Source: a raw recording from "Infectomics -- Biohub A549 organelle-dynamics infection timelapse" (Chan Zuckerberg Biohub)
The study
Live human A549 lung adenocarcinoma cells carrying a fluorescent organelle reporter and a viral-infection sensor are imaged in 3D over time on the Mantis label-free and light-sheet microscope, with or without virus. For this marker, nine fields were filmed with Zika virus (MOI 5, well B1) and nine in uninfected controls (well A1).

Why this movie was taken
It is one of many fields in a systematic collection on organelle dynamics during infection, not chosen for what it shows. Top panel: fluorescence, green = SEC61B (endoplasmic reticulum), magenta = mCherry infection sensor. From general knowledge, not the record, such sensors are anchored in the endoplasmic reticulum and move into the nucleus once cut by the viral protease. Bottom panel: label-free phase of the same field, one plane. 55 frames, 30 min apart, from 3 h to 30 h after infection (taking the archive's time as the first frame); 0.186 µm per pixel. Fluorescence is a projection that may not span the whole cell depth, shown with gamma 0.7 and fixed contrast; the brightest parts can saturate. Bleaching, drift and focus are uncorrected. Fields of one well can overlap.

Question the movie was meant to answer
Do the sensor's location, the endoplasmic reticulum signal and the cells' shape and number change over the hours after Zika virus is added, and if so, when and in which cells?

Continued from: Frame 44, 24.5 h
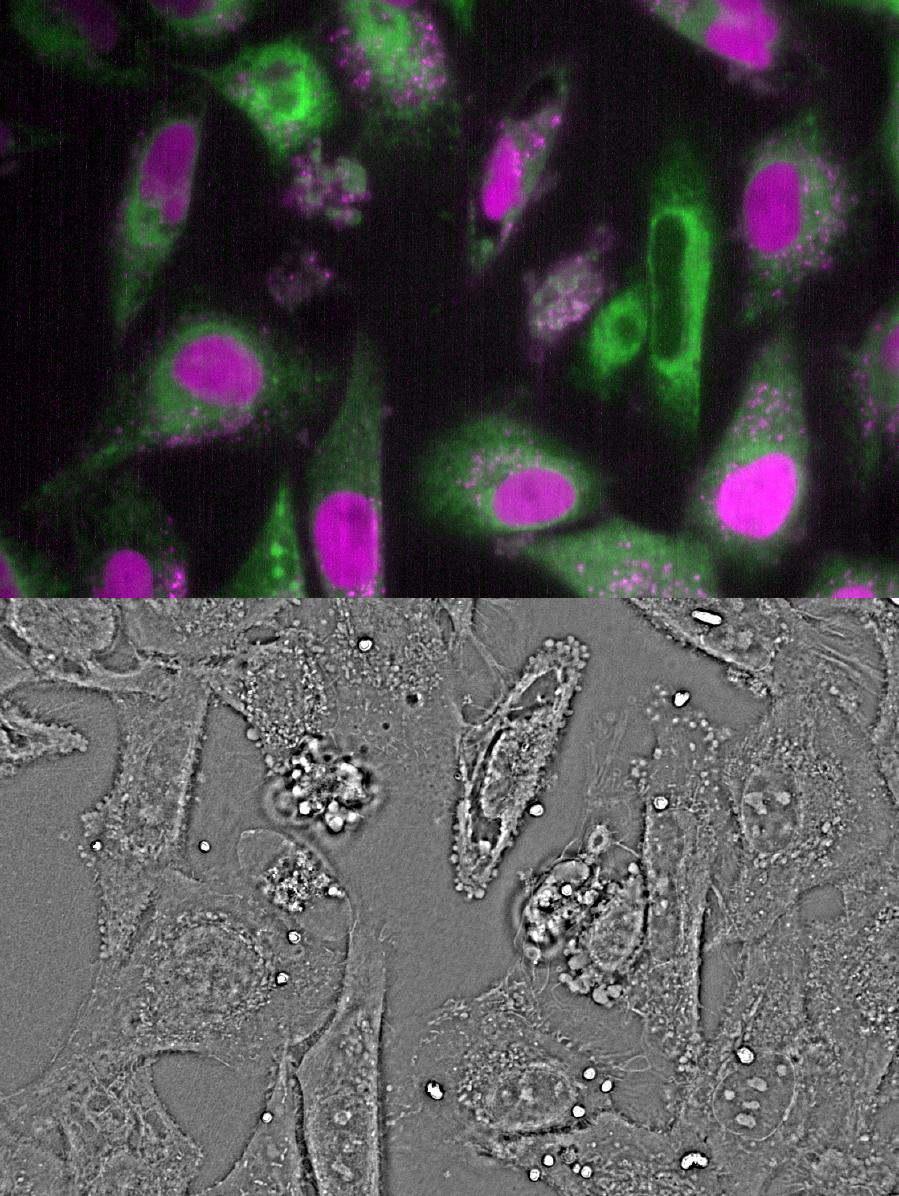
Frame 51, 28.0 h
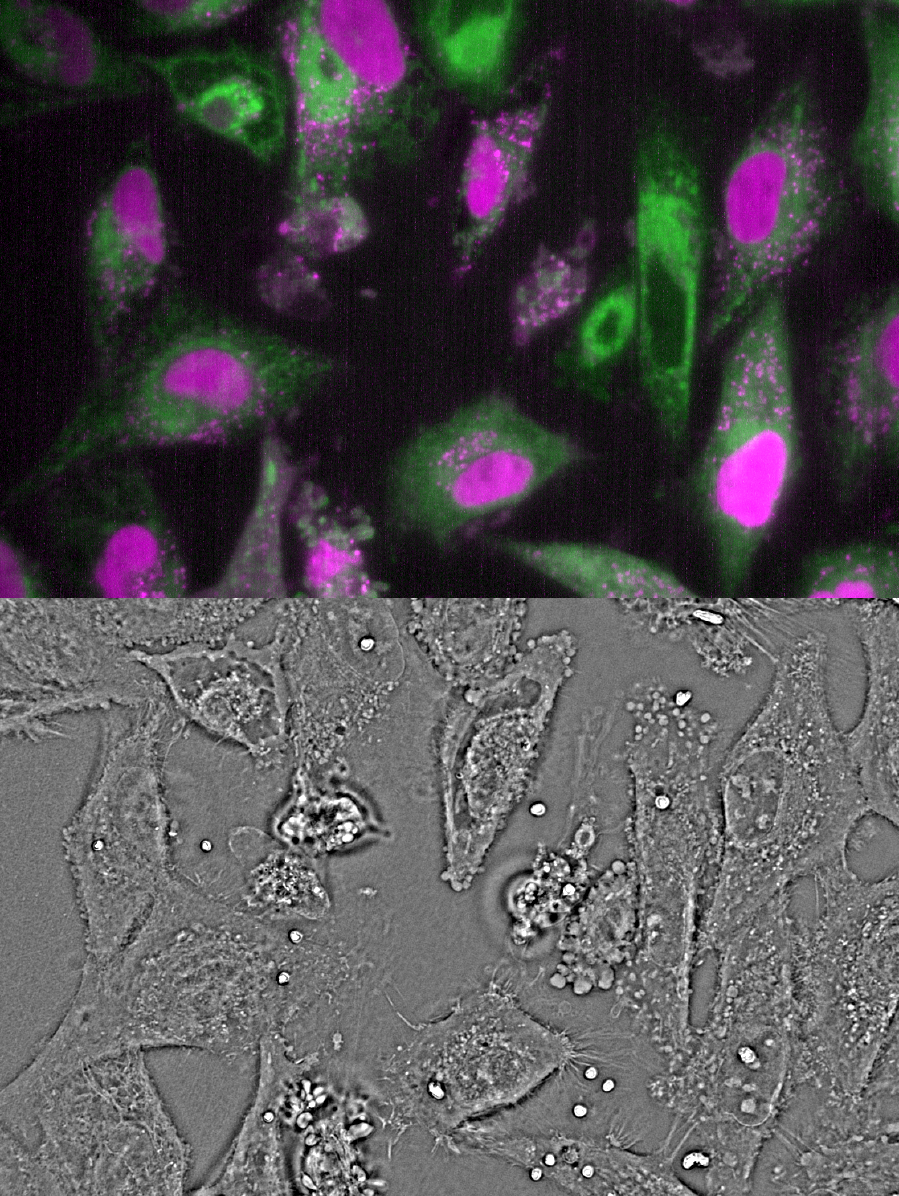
The spindle cell near the lower edge, whose nucleus was rich in mCherry, dies with features of apoptosis. It is still spread at 26.5 h, has collapsed by 27.0 h, and carries large ER-containing blebs around a condensed mCherry mass by 27.5–28.0 h. Its narrow neighbour, still flat, changes too: nuclear mCherry dims at 27.5 h while diffuse signal spreads through its cytoplasm, so its nucleus may be losing its barrier, whether before death or at mitosis.

Three of the four cells seen to die had mCherry-rich nuclei, and the granular cell had too little sensor to judge. Many similar neighbours survive, but two uninfected fields show neither filled nuclei nor such deaths, so a link to Zika is now likely at the level of the population.

The long SEC61B-rich daughter gathers ER into a dense cap at one end of its nucleus from about 26.0 h, and by 28.0 h this encroaches on a shorter nuclear space. Its mother's patch looked similar; viral ER clustering, centrosomal crowding and overexpression all remain possible. The upper cell migrating into the field has dense ER beside a strongly mCherry-positive nucleus, making it the better candidate for a replication compartment.

The upper SEC61B-bright cell shrinks into an angular shape, its ER crowded around a small nucleus, suggesting worsening stress.

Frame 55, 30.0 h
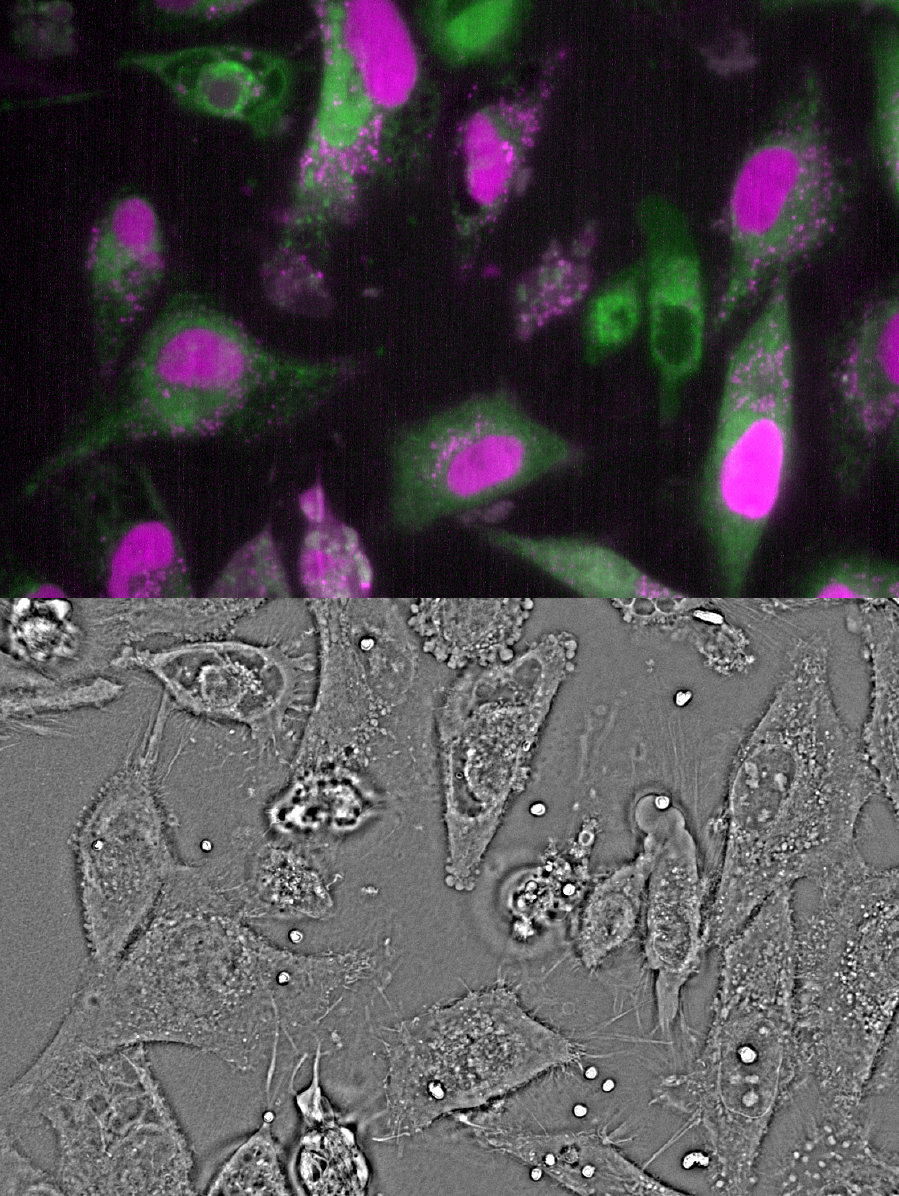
The long SEC61B-rich daughter abruptly contracts, probably beginning to die. It holds its length through 29.5 h; by 30.0 h it has pulled in from both ends, leaving retraction fibres and a smooth, rounded blister at its upper tip. Its shortened nucleus keeps a clear ER rim and still excludes mCherry, so mitosis is unlikely only about 8 h after its birth. Its sister shrinks too. The lineage fails without a visible sensor response, but its sensor is too sparse to say it escaped infection.

Deaths go on. A cell in the upper-left corner, spread at 29.5 h, is a dense refractile ball at 30.0 h. The dying lower spindle cell rounds into a compact lobed body, its condensed mCherry spreading out, and its narrow neighbour pulls back with sensor still spread through its cytoplasm. One old corpse below the migrating upper cell loses its fluorescence by 30.0 h though phase still shows it, suggesting leakage or loss of focus.

Nuclear mCherry persists in most survivors, at about three to five times the cytoplasm. Two uninfected fields keep nuclei dimmer than cytoplasm to 30 h and show no blebbing deaths, so the nuclear signal reports Zika protease with good confidence and the deaths are probably viral.

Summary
SEC61B marks the ER, where Zika makes its polyprotein and protease; a cut sensor should release mCherry into the nucleus. From 3 to 6.5 h, nuclei stayed darker than cytoplasm and mCherry lay mainly in puncta, probably lysosomal. Nuclear mCherry first equalled the cytoplasm in one cell at 7.5 h, exceeded it in several by 9.5–10.5 h and in most by 11.5–12.5 h, and was about three to six times brighter by 19.5 h. SEC61B dimmed overall, in uninfected fields too and so probably from bleaching; a general signal gain does not explain the rise.

The cells kept dividing at first: at 5.5–6, 10–10.5, 11.5–12 and 17.5–18 h, probably at 7.5–8 h, then a slower division at 19–21.5 h. Mitosis dispersed nuclear mCherry, and most new nuclei regained it. Deaths with apoptotic features began at 16 h (triangular cell), followed by the granular cell (about 21 h), an upper cell (23 h) and a lower spindle cell (27 h); a corner cell collapsed at 30 h. By then the survivors were sparser, several were shrunken, and a SEC61B-rich daughter was contracting.

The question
Answered for the sensor, partly for the rest. mCherry relocates to nuclei from about 7.5–10.5 h in cells with enough sensor. In two uninfected fields nuclei stay dimmer than cytoplasm to 30 h, and a second infected field fills its nuclei too, so viral cleavage is the best explanation; a dengue reporter of this design responded from about 8 h (PMC9640912). The SEC61B-rich lineage is the main exception, but its mCherry is so weak that a negative nucleus says little. ER changes are local: dense juxtanuclear patches appear from about 9 h in some cells. Comparable compact masses are clear in the second infected field and not seen in the two uninfected ones, but this is a visual impression, and one automated measure of perinuclear ER asymmetry did not separate the wells. Cells narrow and die from 16 h. The uninfected fields show no blebbing deaths and still divide late, so imaging stress alone is unlikely; cell number is confounded by division and migration. Only one well per condition was compared.

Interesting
1. The upper-left daughters divided by 10.5 h and had mCherry-filled nuclei by 11.5 h. Released sensor is probably soluble and imported through new nuclear pores (fairly confident). Photobleaching nuclei, import inhibitors and an uncleavable sensor would test this.

2. The SEC61B-rich mother took about two hours from rounding to two cells, and her daughters differed in size and both shrank by 30 h. Mother and long daughter each formed a juxtanuclear ER patch. High SEC61B may burden ER and mitosis, or infection may go unreported because sensor is sparse (low confidence, one lineage). Track control cells across SEC61B levels, and stain for NS3, double-stranded RNA and pericentrin.

3. Several mCherry-positive nuclei are indented at 19.5 h, with ER in the notch of the upper cell that later died, and the second infected field shows the same pairing. Zika gathers ER into perinuclear replication compartments, present in over 80% of infected cells at 32 h in other work (PMC10754076), but centrosomes, recent division or cell narrowing could also dent nuclei, and a few uninfected nuclei are folded (moderate confidence). Measure nuclear shape in both wells, then stain the notches for viral RNA, vimentin and microtubules.

